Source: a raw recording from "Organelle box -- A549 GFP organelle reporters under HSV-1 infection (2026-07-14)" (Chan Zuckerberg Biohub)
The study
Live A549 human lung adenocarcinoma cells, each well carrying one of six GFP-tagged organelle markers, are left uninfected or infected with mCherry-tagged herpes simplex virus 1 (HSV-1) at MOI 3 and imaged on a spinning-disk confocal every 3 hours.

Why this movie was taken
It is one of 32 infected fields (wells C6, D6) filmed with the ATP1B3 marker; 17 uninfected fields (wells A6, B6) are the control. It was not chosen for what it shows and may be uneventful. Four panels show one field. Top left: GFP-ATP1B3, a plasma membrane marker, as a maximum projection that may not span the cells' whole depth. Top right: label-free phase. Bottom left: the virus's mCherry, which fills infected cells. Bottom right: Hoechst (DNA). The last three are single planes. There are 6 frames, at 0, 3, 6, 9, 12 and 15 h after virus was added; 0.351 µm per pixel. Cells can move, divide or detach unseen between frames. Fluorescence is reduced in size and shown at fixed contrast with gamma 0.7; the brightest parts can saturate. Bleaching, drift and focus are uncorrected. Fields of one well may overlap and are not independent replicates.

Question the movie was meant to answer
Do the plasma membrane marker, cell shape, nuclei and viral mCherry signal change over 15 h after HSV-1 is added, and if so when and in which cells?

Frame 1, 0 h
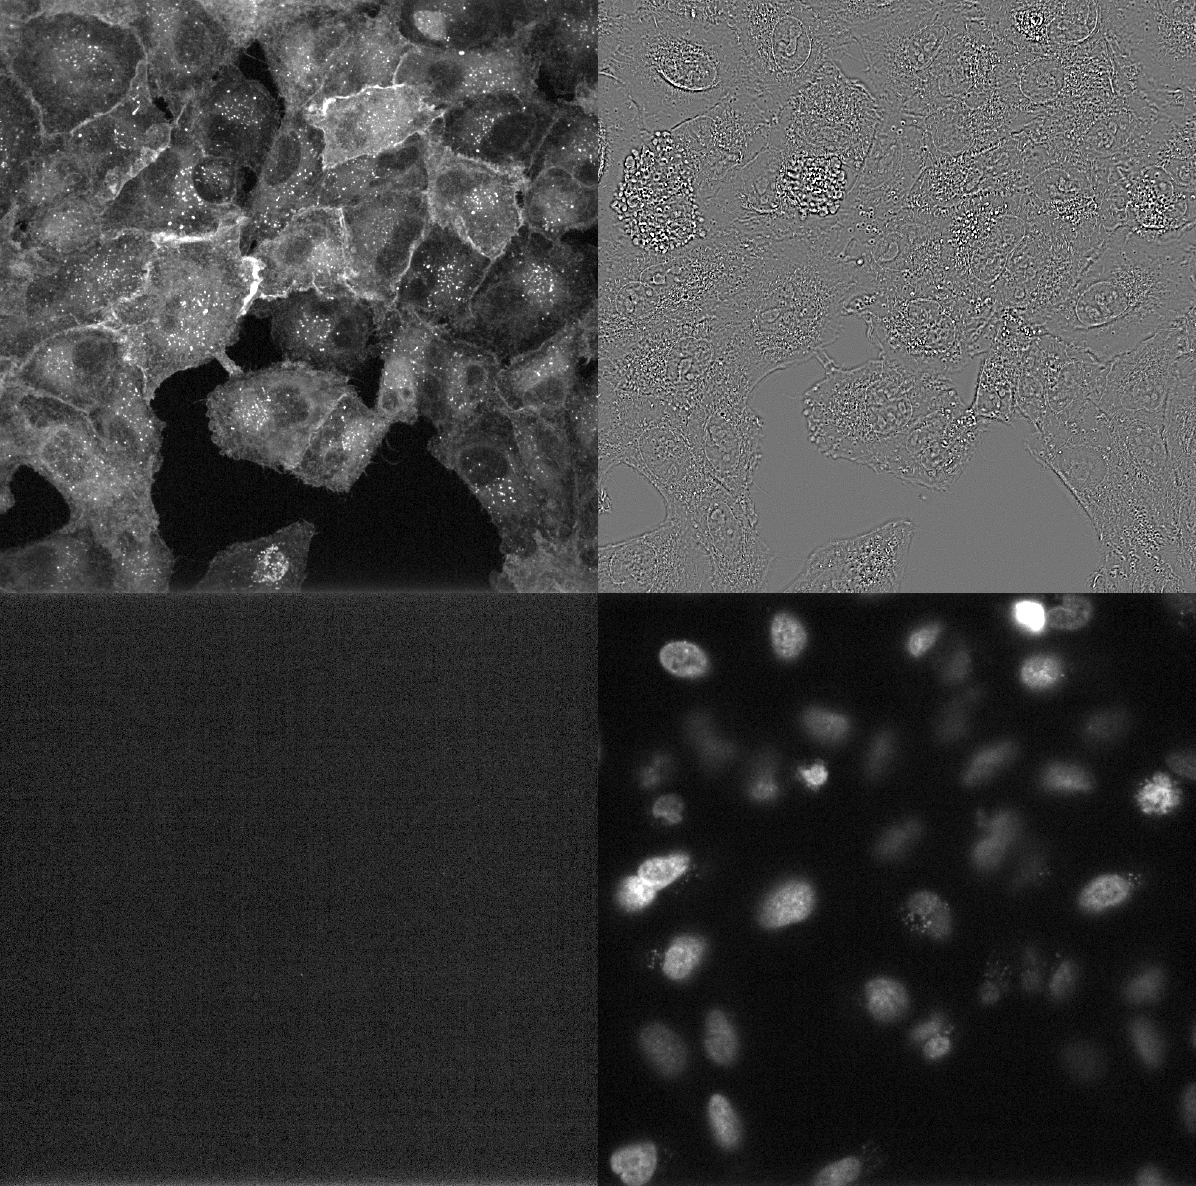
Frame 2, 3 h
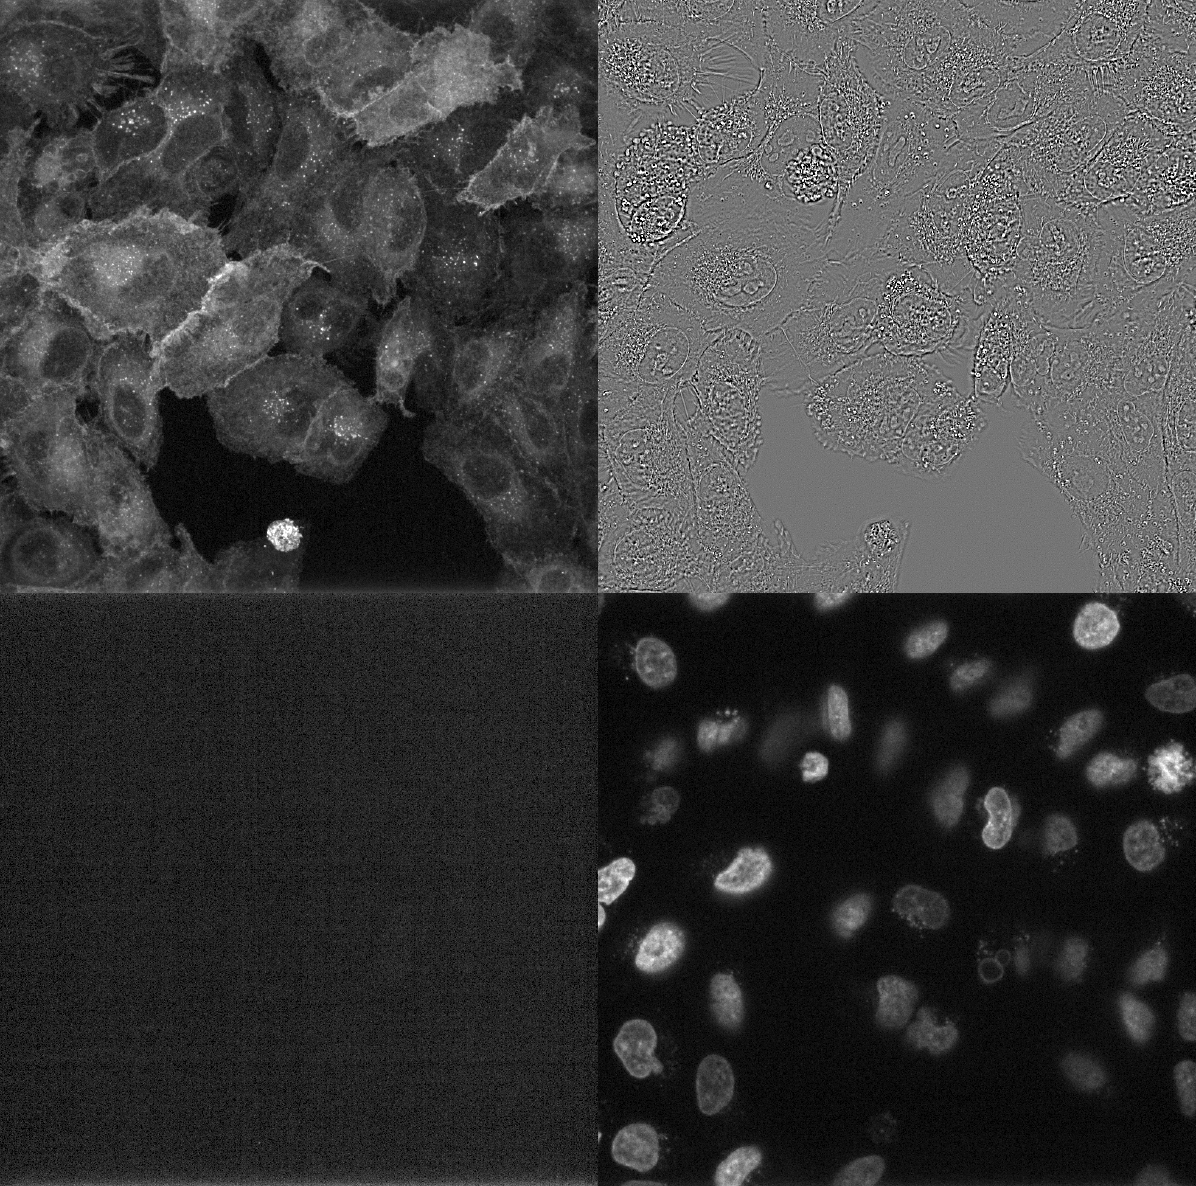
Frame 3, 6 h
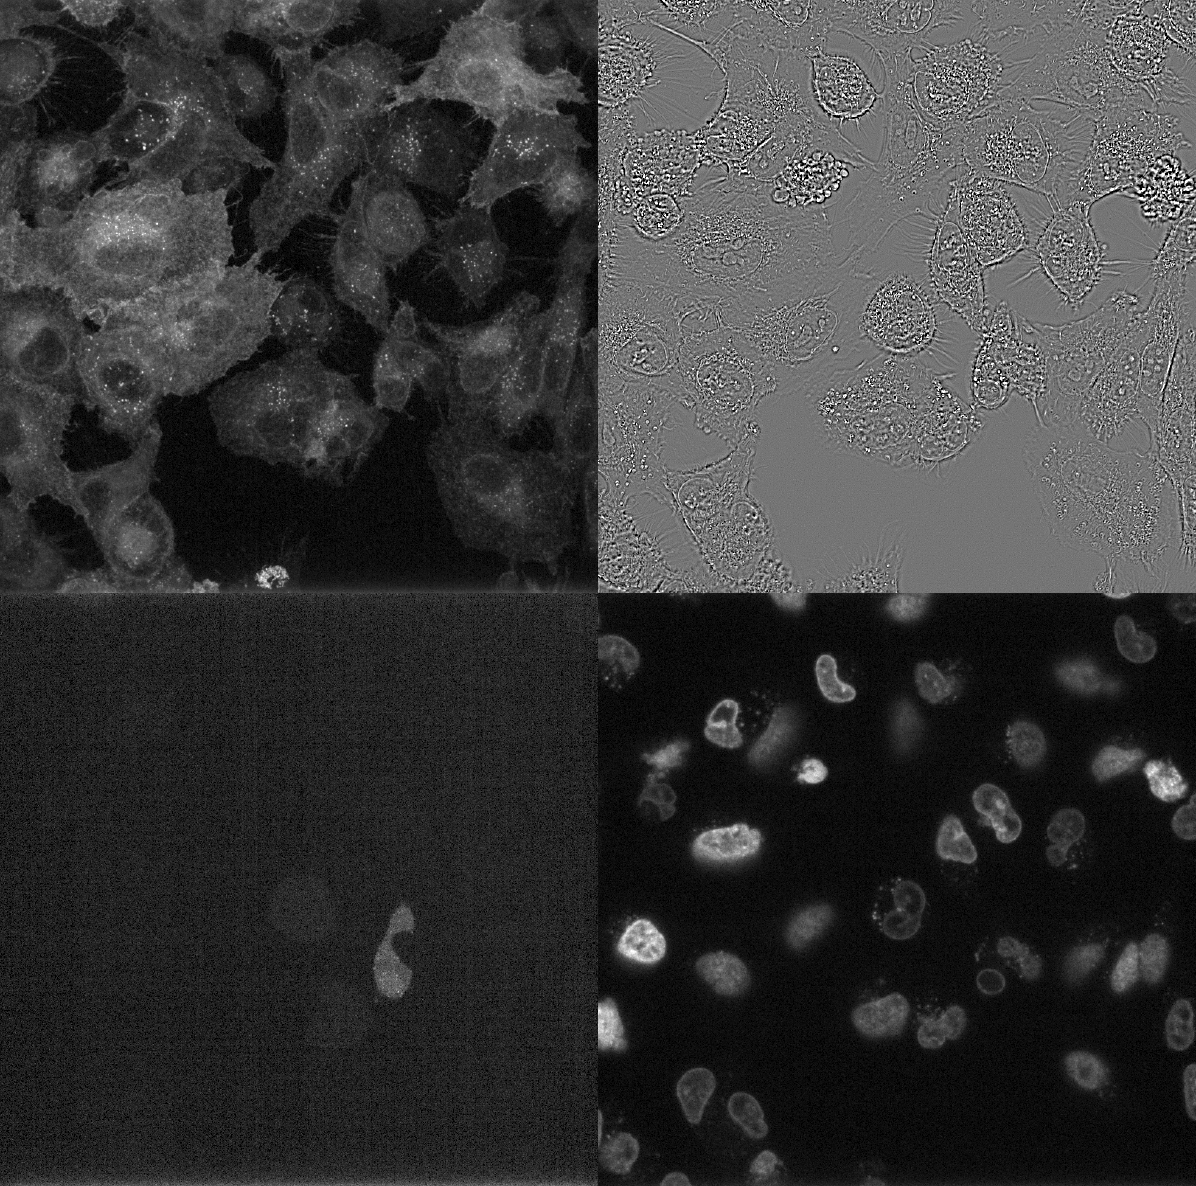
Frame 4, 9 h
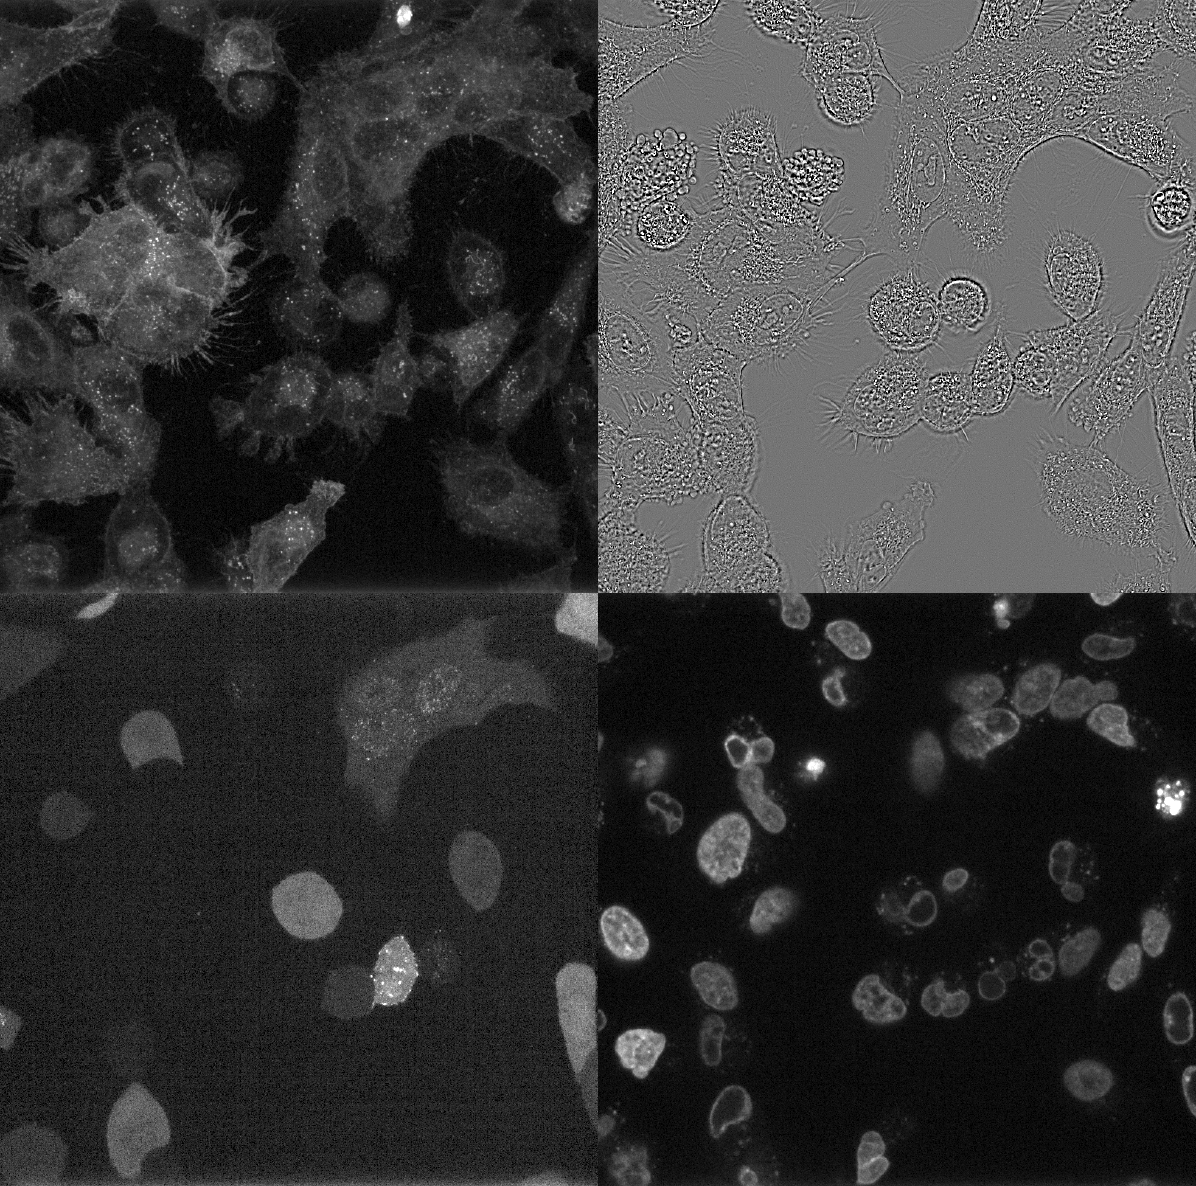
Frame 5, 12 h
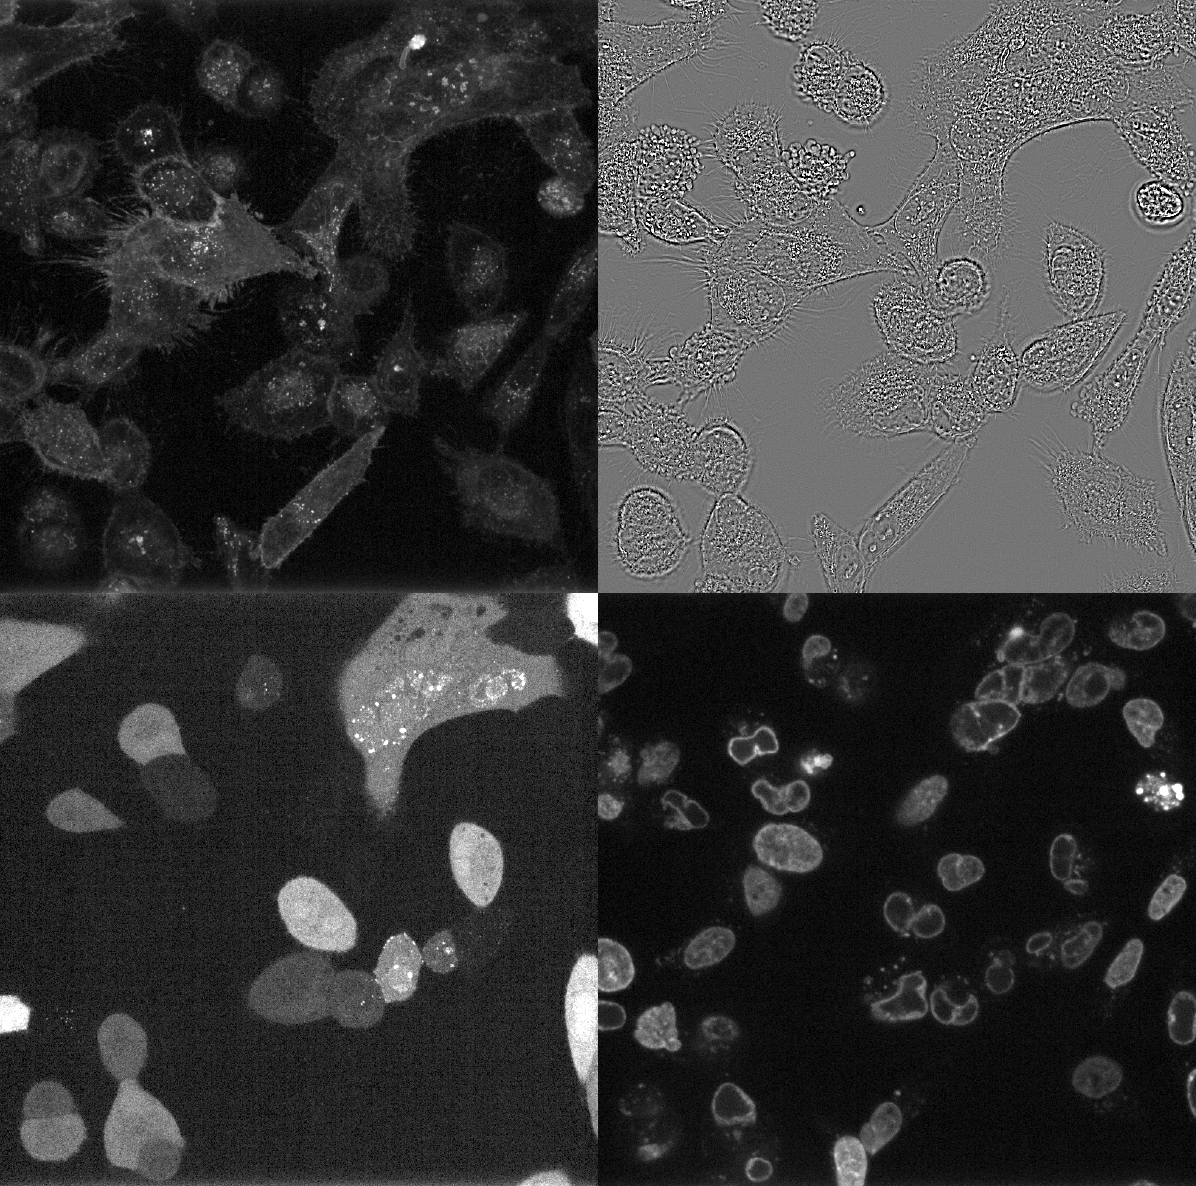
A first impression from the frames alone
Field-wide loss of the Na+/K+-ATPase β3 marker begins before visible viral expression. Seen: GFP-ATP1B3 dims from 3 h in nearly every cell, while viral mCherry is still at background in almost all of them. The notes measured about half the 0 h level at 6 h and a fifth at 15 h, against a loss of only 20-28% in uninfected fields, so bleaching alone is unlikely. Inference: incoming virion factors (for example vhs-type host shutoff), endocytosis and degradation, or secreted signals from other cells may remove the pump subunit before the reporter matures. Loss of a pump subunit could affect adhesion and volume, but only the GFP-tagged protein is observed.

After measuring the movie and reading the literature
Membrane pump marker fades before viral reporter lights
In three filmed fields of lung cells given herpes simplex virus, a fluorescently tagged sodium-pump subunit fell to about half its starting brightness by 6 hours, before most cells showed the virus's red reporter; some of those cells already had infected-looking nuclei, and the cause of the loss was not tested.

The cause of this loss is untested: no turnover measurement, mutant or inactivated virus, or other marker was available here.

What is seen: in 3 of 3 infected fields, from two wells, the tagged sodium-pump subunit fell within cells to 0.68-0.76 of its start at 3 h, 0.50-0.55 at 6 h and 0.20-0.22 at 15 h. In 3 of 3 uninfected fields it held at 0.92-1.01, 0.79-0.84 and 0.64-0.77. Field totals differ more, partly because infected cells retract and uninfected cells fill gaps. Cell by cell the early claim is weaker: at 3 h about 28 of 31 tracked infected nuclei were below their start, but so were 18 of 31 controls; below 0.8 of start were about 16 against 2.

The red reporter was visible in about 2 of 91 nuclei at 3 h and 6 of 102 at 6 h. Loss had no significant relation to reporter onset (rho 0.17, P=0.37, n=31), although cells with earlier onset tended to lose more, and groups are tiny. Seven cells that never turned red lost as much.

Loss before the reporter is not loss before infection. At 6 h, 17 of 93 in-focus red-negative nuclei had hollowed chromatin against 3 of 87 controls. A stricter score, tried first, found only 3 of 92 against 0 of 83, and slightly sharper focus in infected fields may help the second score. The other 76 nuclei, and all cells at 3 h, are taken as infected only from the nominal MOI and later fate.

I favour host shutoff plus ordinary turnover, at about 50%. Published mRNA decay and translation shutoff are early enough. Against it, the first 3 h interval was faster than the second in all three fields, where stopped synthesis predicts a lag, and only 4 of 400 tagged proteins responded in an earlier HSV-1 screen. Virus-driven removal remains open at about 25%; early dots did not accumulate, but that test is weak because dots fell in controls too. An inoculum effect could explain the first interval.

The maximum projection follows the brightest voxel, so cell rounding could produce part of the late fall. At 3 h cells in the main field were still spread, so it is a poor account of the start.

The nearest paper opened is that 400-protein screen (PMC5676043). What remains new is this particular membrane pump subunit in A549. Proteomic tables of PMC7539533, unread, may already list it. The record has no paper.

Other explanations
1. Virus-driven endocytosis/degradation of ATP1B3 (about 25%). For: fast first interval; regulated beta1 degradation exists in A549 under high CO2 (PMC8283768). Against: early punctate signal fell with the diffuse signal (spot sum 0.32, 0.45, 0.37 at 6 h; spot fraction 0.15 to 0.10 in main), so no growing vesicle pool, though quenching could hide one. Spot sum also fell in controls (0.60-0.75), so this test is weak. Membrane was not separated from cytoplasm.
2. Inoculum, medium, toxicity or virion binding without replication (about 12%). For: fast loss in 0-3 h, before any nuclear change. Against: loss continues to 15 h. No mock-inoculum or UV control.
3. Secreted signal to uninfected bystanders (about 5%). For: little relation to mCherry; most mCherry-negative nuclei not hollowed. Against: nominal MOI 3 leaves about 5% uninfected (Poisson, inferred); few expressing cells at 3 h to signal.
4. Imaging (about 8% as main cause). The GFP is a maximum projection: it follows the brightest voxel, not total protein, so rounding, lost junction overlap or cells leaving the stack could lower it without protein loss. Part of the late fall may be this; it is not testable without the stacks. At 3 h the main-field cells are still spread (coverage 0.91), which argues against it early. Bleaching explains a 20-36% in-cell control loss only if light doses matched, which is unverified. Hoechst is defocused at 0 h in both conditions. Display gamma was undone.

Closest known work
Nearest: PMC5676043 (opened at passages): time-lapse of 400 YFP-tagged host proteins in HSV-1-infected cells; SUMO2 and RPAP3 fall early, ICP0-dependent; 4 of 400 respond. Same: early live loss of a tagged host protein. Differs: H1299 cells, ATP1B3 not found in passages read. Left as new: ATP1B3, a plasma membrane pump subunit, in A549, falling before the reporter is visible.
PMC7539533 (opened at passages): HSV-1 time-course proteomics and 6 h surface profiling; pUL56-dependent surface losses, late general decline. Bulk, HaCaT; no ATP1B match in text; its tables could not be checked and may contain it.
PMC6070287 (opened at passages): shutoff before detectable antigen; nascent synthesis, not an existing membrane protein.
PMC7925104 (opened at passages): vhs mRNA decay; RNA.
PMC7948757 (opened at passages): staged live HSV-1 remodelling; mCherry-gC appears at stage 3; no pump measurement found.
PMC13644772 (opened at passages): pUL56 removes neuronal ion channels; no sodium-pump match.
PMC8283768 (opened at passages): Na,K-ATPase beta endocytosis/degradation in A549, no virus.
PMC6930547 (opened): 293T proteomics; no ATP1A/ATP1B match.

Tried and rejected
First chromatin-void score (>20% of interior below 0.55 of rim) found 0/33 mCherry-negative nuclei at 6 h in the main field, and 3/92 across three fields, against 0/83 controls: nearly negative, though hollow nuclei were visible. It was replaced by a 10th-percentile interior/rim score with a 5% control cut, chosen after the first failed on the same data: exploratory. At 15 h the second score gave 6/20 mCherry-negative (0/1 in C6_2) against 9/115. Rim/centre ratio gave undefined medians and was above 1.1 in up to 18% of control nuclei; dropped. No search hit reported ATP1B3 in HSV-1 infection, but search covers titles and abstracts only. A per-cell 6 h count was not run because the call budget was spent.

